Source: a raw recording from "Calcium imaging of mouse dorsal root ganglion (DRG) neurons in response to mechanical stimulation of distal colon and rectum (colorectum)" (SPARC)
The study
The authors remove mouse colorectum with its nerves and DRGs attached, keep it in 32–34°C Krebs solution, and image ganglia while stimulating the colorectum mechanically (distension, mucosal shear) and then chemically, to characterize colorectal sensory neurons and map their locations across ganglia.

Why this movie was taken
It is one of many recordings, covering several spinal levels, mice and stimuli, and was not chosen for what it shows. It films the L2 DRG of mouse 20191129 (male, 8.8 weeks, saline group), widefield. VGLUT2 neurons express GCaMP6f (brighter when calcium rises). The stimulus, inferred from the file name, is probably graded distension (15 to 60 mmHg); onset times are not recorded. "lyr2" may mean a second focal layer (unsure). Top: fluorescence, reduced in size. Bottom: same field aligned, each spot's rise over baseline relative to its surroundings (black none, white 4%), lightly smoothed; whole-field changes are hidden, and movement, focus shifts or debris can light it up. 175 frames, one in 20 of 3500, about 0.2 s apart, 0 to about 35 s (timed from this mouse's other recordings); brief events can be missed. Scale unknown.

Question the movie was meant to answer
Does calcium change in any neurons of this ganglion during the recording, and if so where and when?

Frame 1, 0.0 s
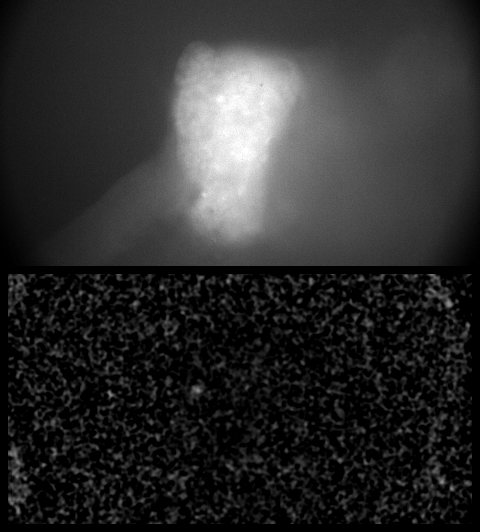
The L2 dorsal root ganglion holds the cell bodies of sensory neurons, packed with satellite glia, and its VGLUT2 neurons carry GCaMP6f. Each neuron sends one axon that splits into a peripheral branch, some of which reach the colorectum through the lumbar splanchnic pathway, and a central branch to the spinal cord. Stretching the gut wall is known to open mechanically gated channels in the endings; spikes then travel up the axon and can invade the soma, where voltage-gated calcium channels let calcium in and GCaMP brightens. The probable distension therefore asks which somata receive colorectal input, and most should stay silent, because visceral afferents are a small minority in any ganglion.

At this moment the ganglion is largely at rest. Its neurons glow densely through resting GCaMP fluorescence and tissue autofluorescence, with out-of-focus cells blurring soma outlines, and a fainter nerve or root trunk leaves one flank. Against baseline, almost nothing stands out from noise except one weak, roughly soma-sized spot inside the ganglion, near its margin on that same flank. This may be a neuron with raised calcium, perhaps spontaneously active or already driven, but one frame cannot exclude a slight focus difference. The weak patches at the field's borders lie outside the ganglion and are not neuronal.

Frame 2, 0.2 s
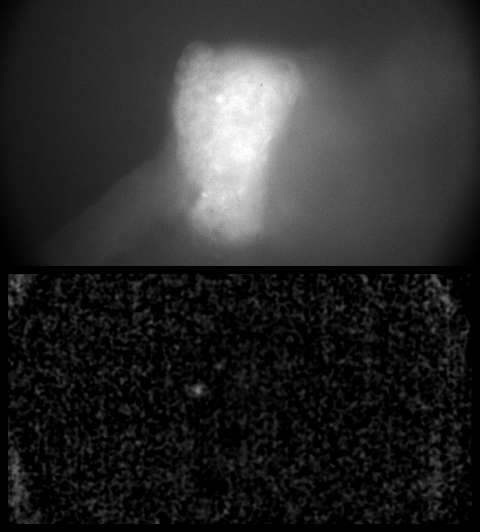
The ganglion remains mostly quiet, and the one candidate neuron near the nerve-side margin is still slightly above its baseline. Its soma-sized signal keeps the same place and about the same strength in a second frame while the surrounding noise changes, so random noise is now an unlikely explanation. Calcium in this cell may be held up by ongoing firing, or may be clearing slowly after spikes before the recording began: in DRG somata, calcium is typically removed over hundreds of milliseconds to seconds, so 0.2 s is too short to separate the two. Fine detail toward the ganglion's narrow end looks a little crisper, so a small focus shift remains a rival explanation.

A much fainter spot deeper in the ganglion coincides with a cell that is already bright at rest, but it barely exceeds the noise and is not yet a response. No group of neurons has been recruited, and nothing yet ties the candidate's signal to distension.

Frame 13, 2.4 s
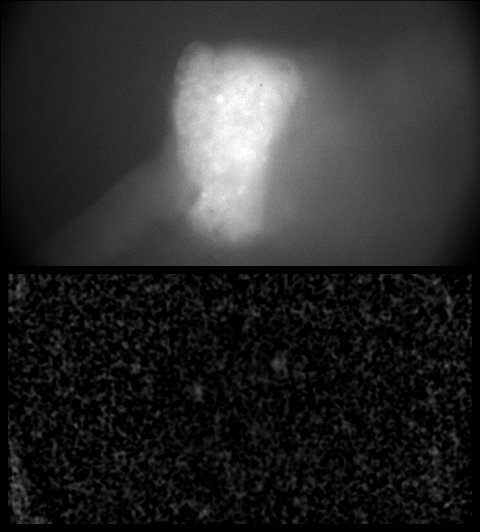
The neuron near the nerve-side margin is slowly losing its raised calcium: its signal stays in place and falls to about 60% of its starting strength by 2.4 s, still clearly above noise. That favours calcium being cleared after spikes fired before or around the start of the recording, by pumps, mitochondria and exchangers, over strong ongoing firing. The decline looks slower than GCaMP6f's own off-kinetics, so residual calcium or a few further spikes probably prolong it.

At about 1.6 s the ganglion slides by roughly 1% of its width toward its nerve-trunk flank and stays there. Another distension recording of this ganglion moves at the same moment, while its two shear recordings stay still, so a first pressure step has probably begun and is pulling on the nerve.

As the first cell fades, a second candidate appears near the opposite margin, in the ganglion's wide part. It is barely hinted at by 2.0 s and is by 2.4 s a diffuse, roughly soma-sized patch about as strong as the fading cell, as expected if a neuron below the focal plane has begun to fire. It follows the shift by less than a second, which fits an afferent driven by the step, but also a movement effect near a sloping margin. The rest of the ganglion stays quiet, with no sign of group recruitment.

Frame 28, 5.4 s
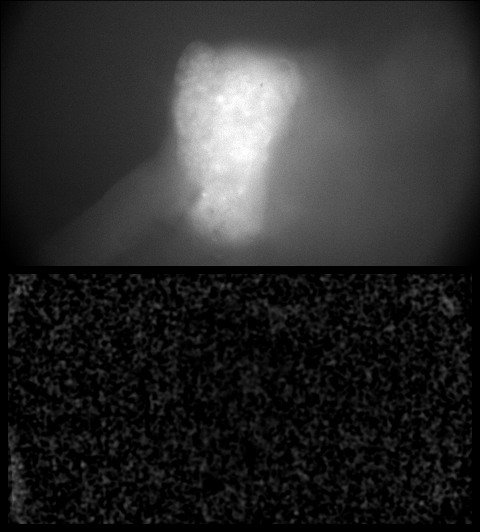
Both candidate neurons return to baseline, and the ganglion is quiet again by 5.4 s. The second candidate, in the wide part, did not build into a sustained response: it was weaker by 2.8 s and lost in the noise by 3.4 s, about a second after it was clearest. A small calcium transient from one or a few spikes, then cleared by pumps and exchangers, could behave this way, but so could a brief tissue or focus shift near the sloping margin, so it remains unconfirmed. The neuron near the nerve-side margin lingers longer, at about half its starting strength near 3.6 s and faintly visible until about 4.4 s, which extends its slow decline and still fits residual calcium being removed.

A faint, diffuse patch now lies along the edge of the wide end. It is barely above noise and more probably reflects slight edge movement than a firing soma. The ganglion stays displaced toward its trunk flank throughout, so the probable first distension step is still held. No neuron shows the sustained rise expected from a slowly adapting stretch-sensitive afferent, so few visible neurons here can be receiving strong input at this pressure.

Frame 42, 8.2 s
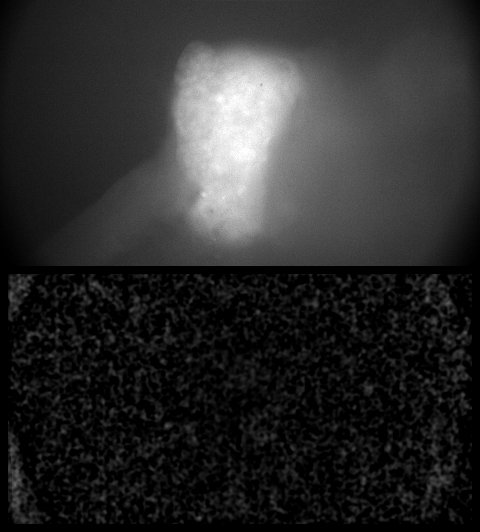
The ganglion stays quiet from 5.4 to 8.2 s: no soma shows a calcium rise that stays in place and outlasts the flicker between frames. Neither earlier candidate fires visibly again. For the neuron near the nerve-side margin, this argues against regular, strong spontaneous firing and fits an isolated bout whose calcium has now been cleared. The faint patch along the wide end's edge did not persist, which supports edge movement or noise over a firing neuron.

This silence carries some weight, because relative noise is low over the bright ganglion and a sustained rise of a few percent in a soma near focus should stand out. Single spikes, deeper neurons blurred by overlying cells, and events falling between frames could still be missed. At 8.0 s the ganglion slides back toward its starting position, about 6.4 s after it was first displaced, as expected if the first distension step has been released. That step is therefore probably below the threshold of the afferents visible here, or their endings had adapted within its first seconds. The strengthening patches at the field's borders lie outside the ganglion and are not neuronal.

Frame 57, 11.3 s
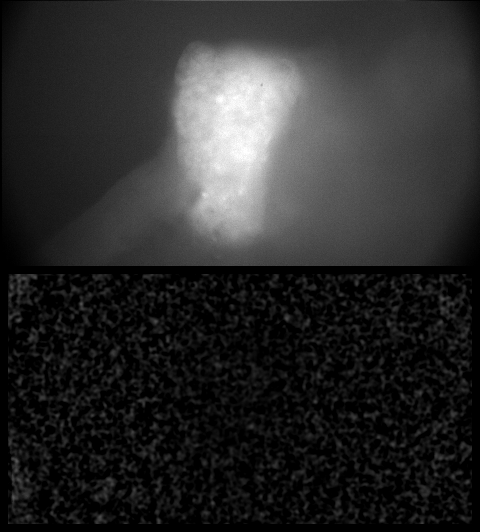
One neuron deep in the middle of the ganglion probably fired briefly. A compact signal, absent at 8.2 s, stands clearly above noise at 8.9 s, is weaker in the same place at 9.3 s, and is lost by 9.7 s. A rise within 0.7 s and a fall within less than a second fit one or a few spikes invading the soma, opening voltage-gated calcium channels, with calcium then quickly cleared and GCaMP6f releasing it. In a similar intact mouse DRG preparation, GCaMP6f separates single spikes at up to 4 Hz (PMC6513768). This is a better-defined transient than either earlier candidate, because it is sharp and lies away from the sloping margins where movement misleads. The same spot also brightens twice in a shear recording of this focal layer, so a passing particle is unlikely.

The burst comes about 0.6 s after the ganglion slid back, that is, after the probable release of a distension step, so it is not a response to a pressure onset. It fits spontaneous firing, or perhaps an afferent that fires as the wall relaxes. No neighbour joins it. From about 10.1 s the ganglion is displaced toward its trunk flank again, further than before by 11.3 s, so a second pressure step has probably begun, and no soma answers it yet.

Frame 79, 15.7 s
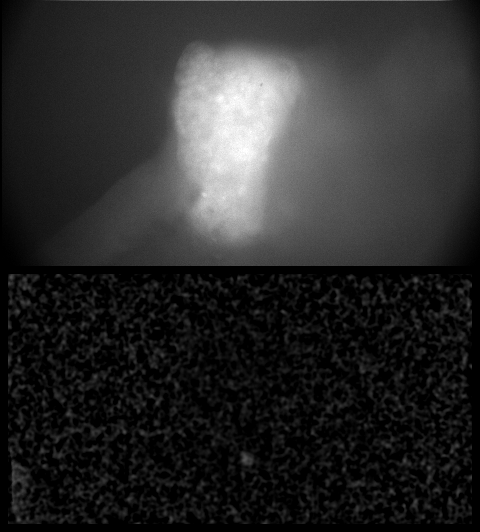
A neuron in the ganglion's narrow half, toward the flank away from the nerve trunk, now holds its calcium up, the first such signal to begin during the recording and last. Its soma-sized signal is absent at 12.7 s, clear at 13.5 s, and still in place at 15.7 s, at roughly steady strength. One brief burst should largely have cleared by now, so repeated spikes are probably renewing calcium entry through voltage-gated channels.

A second neuron, in the wide part near the same flank, brightens at 13.5 s but is lost by 14.3 s. It lies exactly where the earlier unconfirmed candidate lay, so the same cell has probably fired again.

The ganglion is already displaced and lies still while both signals begin, and its sharpness changes by less than 1%, so movement and focus are weak explanations. Both rise about three seconds into the probable second distension step. Their shared onset could mean a common input, such as a slow rise in wall tension or a gut contraction, with one afferent adapting slowly and the other rapidly, but this is a guess; a direct response to the pressure onset would have come earlier.

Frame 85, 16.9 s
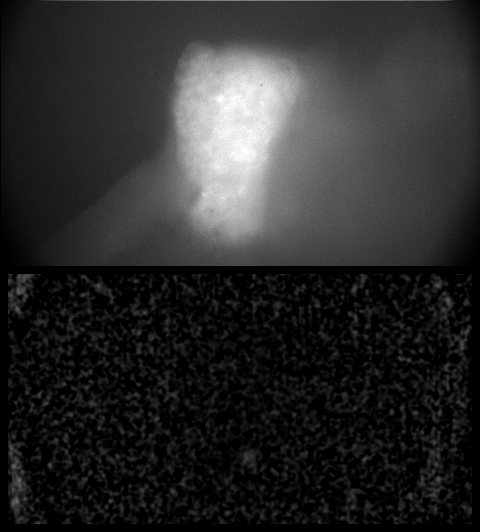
The neuron in the ganglion's narrow half loses part of its calcium signal and then begins to regain it. The signal is near full strength until 15.9 s, falls to roughly 60% by 16.5 s, and is climbing again, in the same place, at 16.9 s. A pause or slowing of firing would fit, with pumps, exchangers and mitochondria briefly removing calcium faster than spikes renew it.

The dip comes as the ganglion slides back toward its starting position, from about 16.4 s, which probably marks release of the second distension step. Movement is therefore a serious rival explanation for so short a dip. If distension alone drove this cell, its calcium should keep falling after the release, and the recovery under way at 16.9 s argues against that. The strengthening patches along the field's dark rim reflect the same slide. No other neuron joins in, so there is still no group recruitment.

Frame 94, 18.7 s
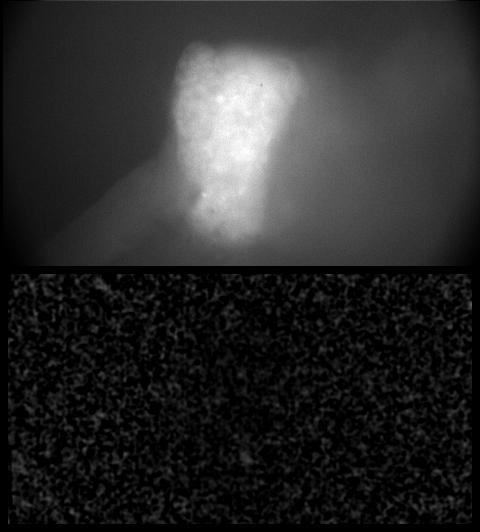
The neuron in the ganglion's narrow half returns to its earlier calcium level. Its soma-sized signal, still in the same place, is by 17.3–17.7 s as strong as at 15.7 s, then eases to about three quarters of that by 18.3–18.7 s. Calcium is therefore being renewed by further spikes, rather than draining away in a tail from one burst, although the second easing is close to the frame-to-frame flicker.

The recovery happens while the ganglion lies near its undisplaced position, after the probable release of a distension step. Firing in this cell thus outlasts the pressure, as spontaneous activity, afterdischarge or a separate gut contraction could produce. At about 18.5–18.7 s the ganglion is pulled toward its trunk flank for a third time, further than before, and the change in the patches at the field's dark rim comes from this shift. No soma brightens with it so far.

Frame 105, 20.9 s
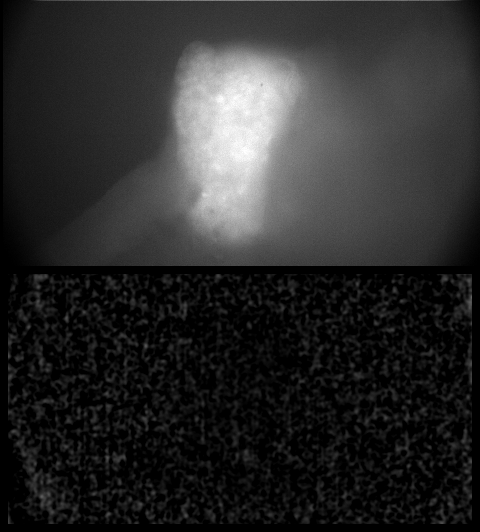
The neuron in the ganglion's narrow half keeps its calcium raised for almost two more seconds, then nearly returns to baseline. Its soma-sized signal recovers by 19.3 s, is again close to its earlier full strength at 20.1–20.3 s, then weakens by 20.5 s and is lost toward noise at 20.9 s.

Holding near one level for several seconds and then falling within about half a second fits spikes that kept renewing calcium and then stopped or became sparse. The cell was elevated for roughly seven seconds in all, the longest episode so far. That episode began within the probable second distension step, ran through the pause, and ends about two seconds into the third, so it does not follow the pressure in a simple way.

The ganglion stays displaced without moving from 18.7 to 20.9 s, so the fall is not caused by a shift, and sharpness is similar at both ends. No other soma responds to the third step by 20.9 s.

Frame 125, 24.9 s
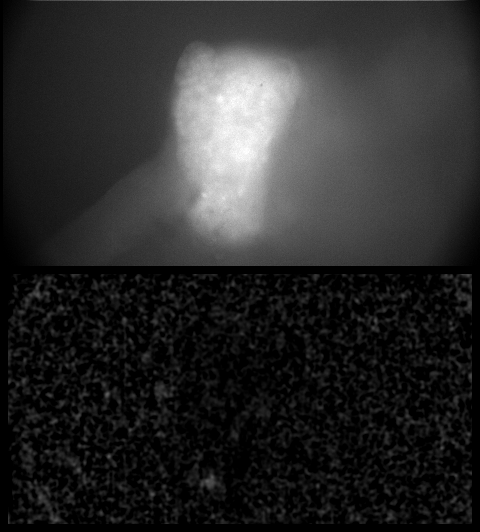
A different neuron, at the ganglion's narrow end near the nerve-trunk flank, probably raises its calcium as the earlier narrow-half neuron falls silent. Its broad, roughly soma-sized signal is absent at 20.9 s, faint at 21.5 s, strongest near 22.9 s, and about a quarter weaker but still in place at 24.9 s. A rise over about a second, then a plateau of about two seconds, fits a train of spikes adding calcium faster than the soma clears it, rather than one spike. It begins about 2.5 s into the probable third distension step, while the displaced ganglion lies still, so it could be a higher-threshold or slowly recruited afferent.

The main rival is local: small dark specks lie in the same part of the ganglion, one of them beside the signal, so its movement or defocus could brighten this spot without calcium.

A second, much sharper spot flashes at 21.9 s in the wide half near the nerve-side margin. It is bright in one frame and absent from the next before display smoothing, and a short streak then appears outside the margin beside it. That is too quick for calcium clearance in a soma and fits a drifting particle. Cells still brighten singly, without group recruitment.

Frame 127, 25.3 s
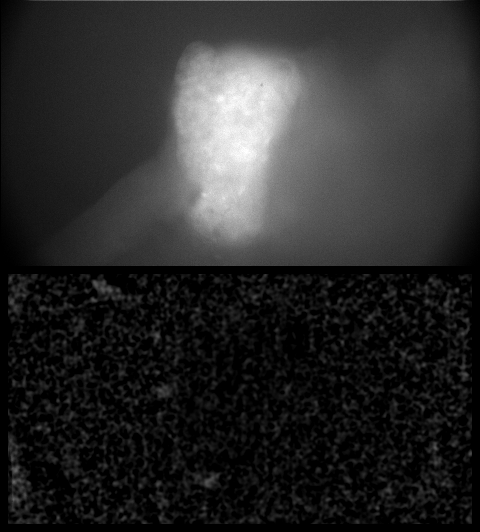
The neuron at the ganglion's narrow end, near the nerve-trunk flank, keeps a raised but declining calcium level. Its soma-sized signal stays in the same place, a little above its 24.9 s strength at 25.1 s and weaker and more diffuse at 25.3 s. Slower firing, with pumps and exchangers starting to outpace calcium entry, would fit after more than three seconds of elevation, but one weaker frame is close to the flicker. The neighbouring dark speck remains a rival explanation.

At 25.1 s the ganglion springs back toward its starting position, about 6.5 s after it was last displaced, so the third distension step has probably been released. The narrow-end signal does not jump with this recoil, which argues that displacement alone did not create it. A compact spot beside the nerve-side margin peaks at 25.1 s and fades by 25.3 s. It lies just outside the ganglion, where no somata are visible, and appears with the recoil, so it is more probably moving tissue or debris than a firing neuron. No new soma inside the ganglion joins in.

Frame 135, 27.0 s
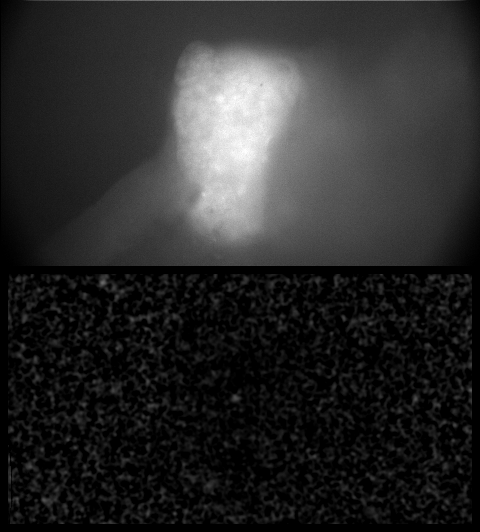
A neuron in the middle of the ganglion probably raises its calcium while the narrow-end neuron loses its own. The middle cell's compact signal is absent at 25.3 s, clear but weak at 25.5 s, strongest near 26.4 s and still in place, though weaker, at 27.0 s. A climb over about a second fits several spikes adding calcium faster than the soma clears it, with clearance now starting to win. It lies near the cell that flashed at 8.9 s but is displaced from it by more than the width of either spot, so this is a separate neighbour. Its firing starts about half a second after the ganglion sprang back, in the probable pause between distension steps, so it is not a direct response to rising pressure. The spot is smaller than the marginal candidates, as expected for a soma nearer focus.

The narrow-end neuron fades steadily, from about 60% of its earlier peak at 25.5–26.3 s to under half by 27.0 s. A decline that outlasts the release fits slow clearance of calcium after firing has stopped. The spot outside the nerve-side margin vanished by 25.5 s, which fits moving tissue or debris. The two cells overlap only briefly, which is not group recruitment.

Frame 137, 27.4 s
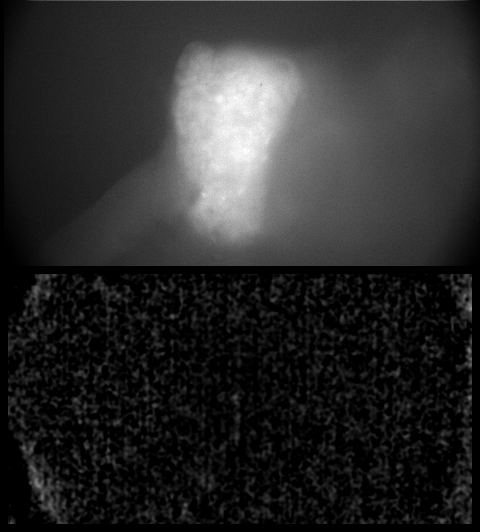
The middle neuron is still clearing calcium. Its compact signal stays in place through 27.2 s and is weak by 27.4 s. A weak vertical streak also appears below it; this is separate from the soma and resembles the faint striping that now crosses the whole field, so it is probably camera pattern exposed by a shift in alignment, and calcium spreading along a process is unlikely. The narrow-end neuron is only a faint patch near noise.

The main event is mechanical: at about 27.1 s the ganglion is pulled sideways within about 0.2 s, toward its nerve-trunk flank, by roughly 3–4% of its width, and stays displaced. It is the fourth and largest such pull. Another distension recording of this ganglion moves in the same steps at the same times, and its two shear recordings do not move, so the cause is probably the colorectum distending and tugging the nerve, rather than stage or bath drift. If so, this is the highest pressure step. The middle cell began firing before the pull, so the pull did not start that episode, and no soma brightens with it so far.

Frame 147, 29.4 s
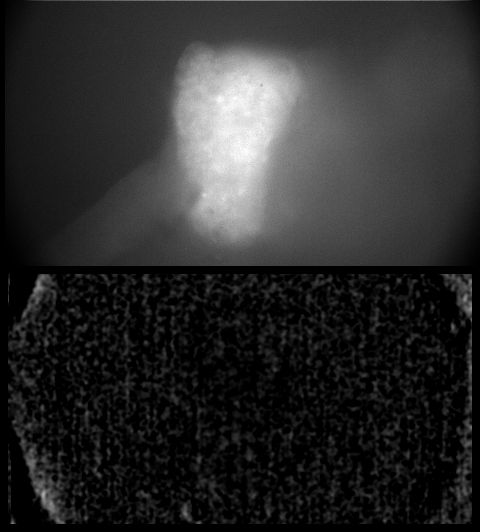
The ganglion stays displaced by the same amount to 29.4 s, so the probable fourth distension step is being held, yet no neuron answers with a clear calcium rise. Two seconds is long enough for sustained firing in a near-focus soma to build GCaMP signal. The pull has therefore not visibly recruited slowly adapting afferents here within its first two seconds.

The narrow-end neuron's signal is only a diffuse trace near noise. The middle neuron's own site is close to noise by 27.8 s; the flickering streak below it follows the striping, so it shows no renewed firing.

A weak, broad patch in the wide part, near the flank away from the nerve, appears from 27.8 s between a dark speck and the place where the wide-part candidate brightened earlier. Because it follows the shift, a movement or focus effect is likelier than a firing cell. A small crescent just outside the narrow end appears with the shift and persists. No somata are visible there, and it is probably dust on the optics revealed by the displacement.

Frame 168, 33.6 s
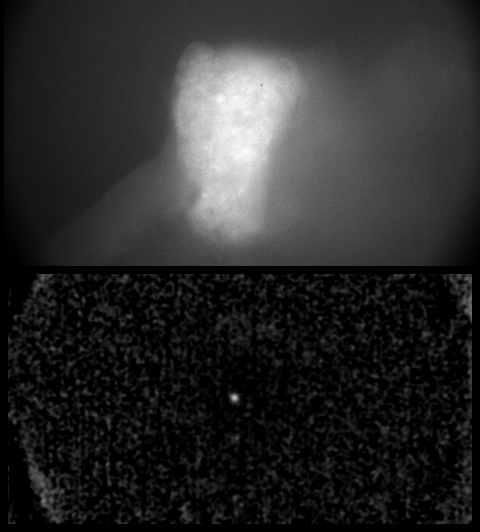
One neuron in the middle of the ganglion produces the strongest and clearest calcium rise so far, in two bouts. A small compact signal appears at 30.6–30.8 s, peaks near 31.1 s and falls almost to noise by 31.8 s. It then returns at 32.0 s, climbs within about a second to near the top of the 4% scale at 32.8–33.0 s, and is weaker but still bright at 33.6 s. The first bout fits one or a few spikes; the second fits a faster train that adds calcium through voltage-gated channels quicker than the soma removes it, with clearance winning after 33.0 s. Its position matches that of the middle neuron that rose near 26.4 s, so the same cell is probably firing again; the cell that flashed at 8.9 s is a neighbour.

The displaced ganglion lies still as each bout begins, and neighbours do not brighten, so movement is an unlikely cause. Firing grows 4–6 s into the probable highest distension step, as a high-threshold or slowly recruited afferent might, but the same cell also fired in the pause between steps, so spontaneous bursting fits too. The ganglion begins to slide back at 33.6 s.

The wide-part candidate near the flank away from the nerve also brightens, most at 31.8 s, close to where it did before; the displacement makes this uncertain. A faint broad patch along the wide end lacks a soma's shape. A few cells are active within seconds of each other, but no group responds together.

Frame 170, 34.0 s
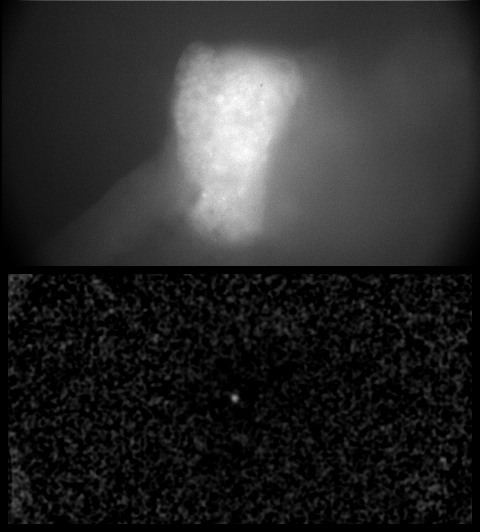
The middle neuron keeps its raised calcium while the ganglion springs back toward its original position. Most of the displacement reverses between 33.4 and 33.8 s: by then the shift-related rim patches and striping have nearly gone, and only weak patches remain at the field's border at 34.0 s. The neuron's compact signal survives in the same place. This is good evidence that neither displacement nor exposed camera pattern created it, and that calcium really rose in this soma.

The signal dims by about a quarter from 33.6 to 34.0 s, as expected if firing has slowed and pumps, exchangers and mitochondria are clearing calcium. The return comes about 6.5 s after the pull, like the earlier ones, and another distension recording of this ganglion recoils at the same time, so it probably marks release of the last pressure step. The neuron had already passed its peak before the recoil, so the release did not start the decline, although it may have ended any remaining drive. The broad patch in the wide end fades as the tissue moves back, so it was probably a movement effect. No other soma responds to the recoil.

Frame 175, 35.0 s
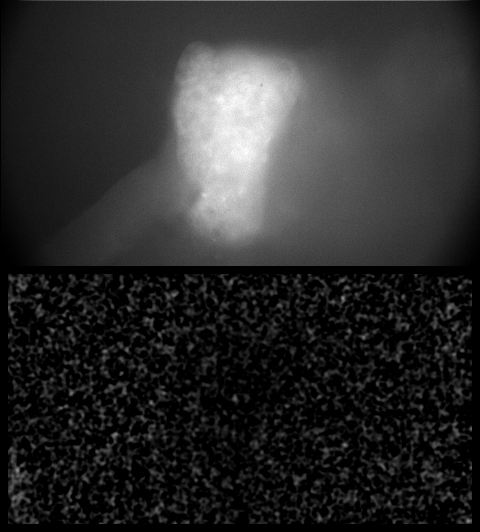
The middle neuron clears most of its raised calcium before the recording ends. Its compact signal stays in place but dims steadily from 34.0 to 34.6 s, and about a quarter of its peak strength remains at 34.8–35.0 s, when field-wide noise is higher and blurs the remainder. The fall from the peak near 33.0 s takes under two seconds without a clear rebound, which fits a spike train that has stopped or become sparse while pumps, exchangers and mitochondria remove calcium. The ganglion hardly moves during this decline, so the recoil did not cause it.

No other soma brightens after the recoil. Across the recording, a few neurons probably raised calcium, mostly singly, this one most convincingly. The ganglion was pulled sideways in four growing steps, which probably mark four distension pressures and give approximate stimulus times. Against those times no neuron responded at every step or promptly at an onset: this cell fired in one pause and late in the last step. Colorectal input and spontaneous firing therefore cannot be told apart with confidence, and no group recruitment was visible.

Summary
DRG somata sit beside the afferent pathway: spikes from peripheral endings can invade them, open voltage-gated calcium channels and brighten GCaMP6f, before pumps, exchangers and mitochondria clear the calcium. In this L2 ganglion most VGLUT2 neurons stayed silent, and the few candidates rose mostly one at a time. A nerve-side neuron was already raised at 0 s and faded by about 4.5 s. A wide-part cell brightened briefly at 2.4 and 13.5 s. A middle soma flashed at 8.9 s. A narrow-half neuron rose by 13.5 s and held a similar level, with brief dips, until about 20.5 s. A narrow-end neuron was raised from about 21.5 s, peaked near 22.9 s and faded by 27 s. A second middle soma, a neighbour of the first, rose near 26.4 s, briefly near 31.1 s, and most strongly at 33.0 s, with about a quarter of that left at 35.0 s. The ganglion was pulled toward its trunk flank four times, by growing amounts, at about 1.6–8.0, 10.1–16.4, 18.6–25.0 and 27.1–33.6 s; these probably mark the distension steps.

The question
Partly answered. Calcium very probably rose in one middle neuron: its compact signal rose three times in one place, reached its peak at 33.0 s while the tissue lay still, and survived the recoil at 33.6–33.8 s. The first middle neuron (8.9 s) is also probable, because the same spot fires in a shear recording of this focal layer. The narrow-half neuron (13.5–20.5 s) is probable, since it rose and fell while the ganglion was still, though its dips may be movement. The nerve-side (0–4.5 s), narrow-end (21.5–27 s) and wide-part (2.4 and 13.5 s) signals are weaker: one was already decaying, one lies beside a dark speck, and one is small and near a sloping margin. A sharp flash at 21.9 s was probably a particle. Frames at 8.2 and 20.9 s show the quiet state. Against the inferred steps, no cell fired at every step or promptly at an onset, so the movie does not show that distension caused any rise.

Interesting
1. Two neighbouring middle neurons fire in short bouts that do not follow the steps: one about 0.6 s after the first release, the other just after the third release and again late in the fourth step. The first also fires in a shear recording, so spontaneous bursting is plausible, but the second's strongest rise falls in the largest step. Confidence is high for location, low for cause. Full-rate traces over repeated distensions and an unstimulated period would test this.

2. The narrow-half neuron stayed raised for about seven seconds, through the pause between the second and third steps. This could reflect spontaneous firing, afterdischarge or a gut contraction between steps. Confidence is moderate for the signal, low for the cause. Simultaneous soma recording would reveal spikes, and relaxing the gut muscle would test the contraction.

3. The ganglion's own movement may record the stimulus. Its four growing pulls, each about 6.5 s long, recur at the same times in another distension recording of this ganglion, and both shear recordings are still. Similar work from an ex vivo mouse colorectum used steps of 15, 30, 45 and 60 mmHg (PMC6513768). Confidence is high that the pulls are stimulus-linked, moderate that each equals one pressure. Logging pressure beside the images, or slackening the nerve, would test it; so would checking whether tugging the nerve without distension makes any soma fire.

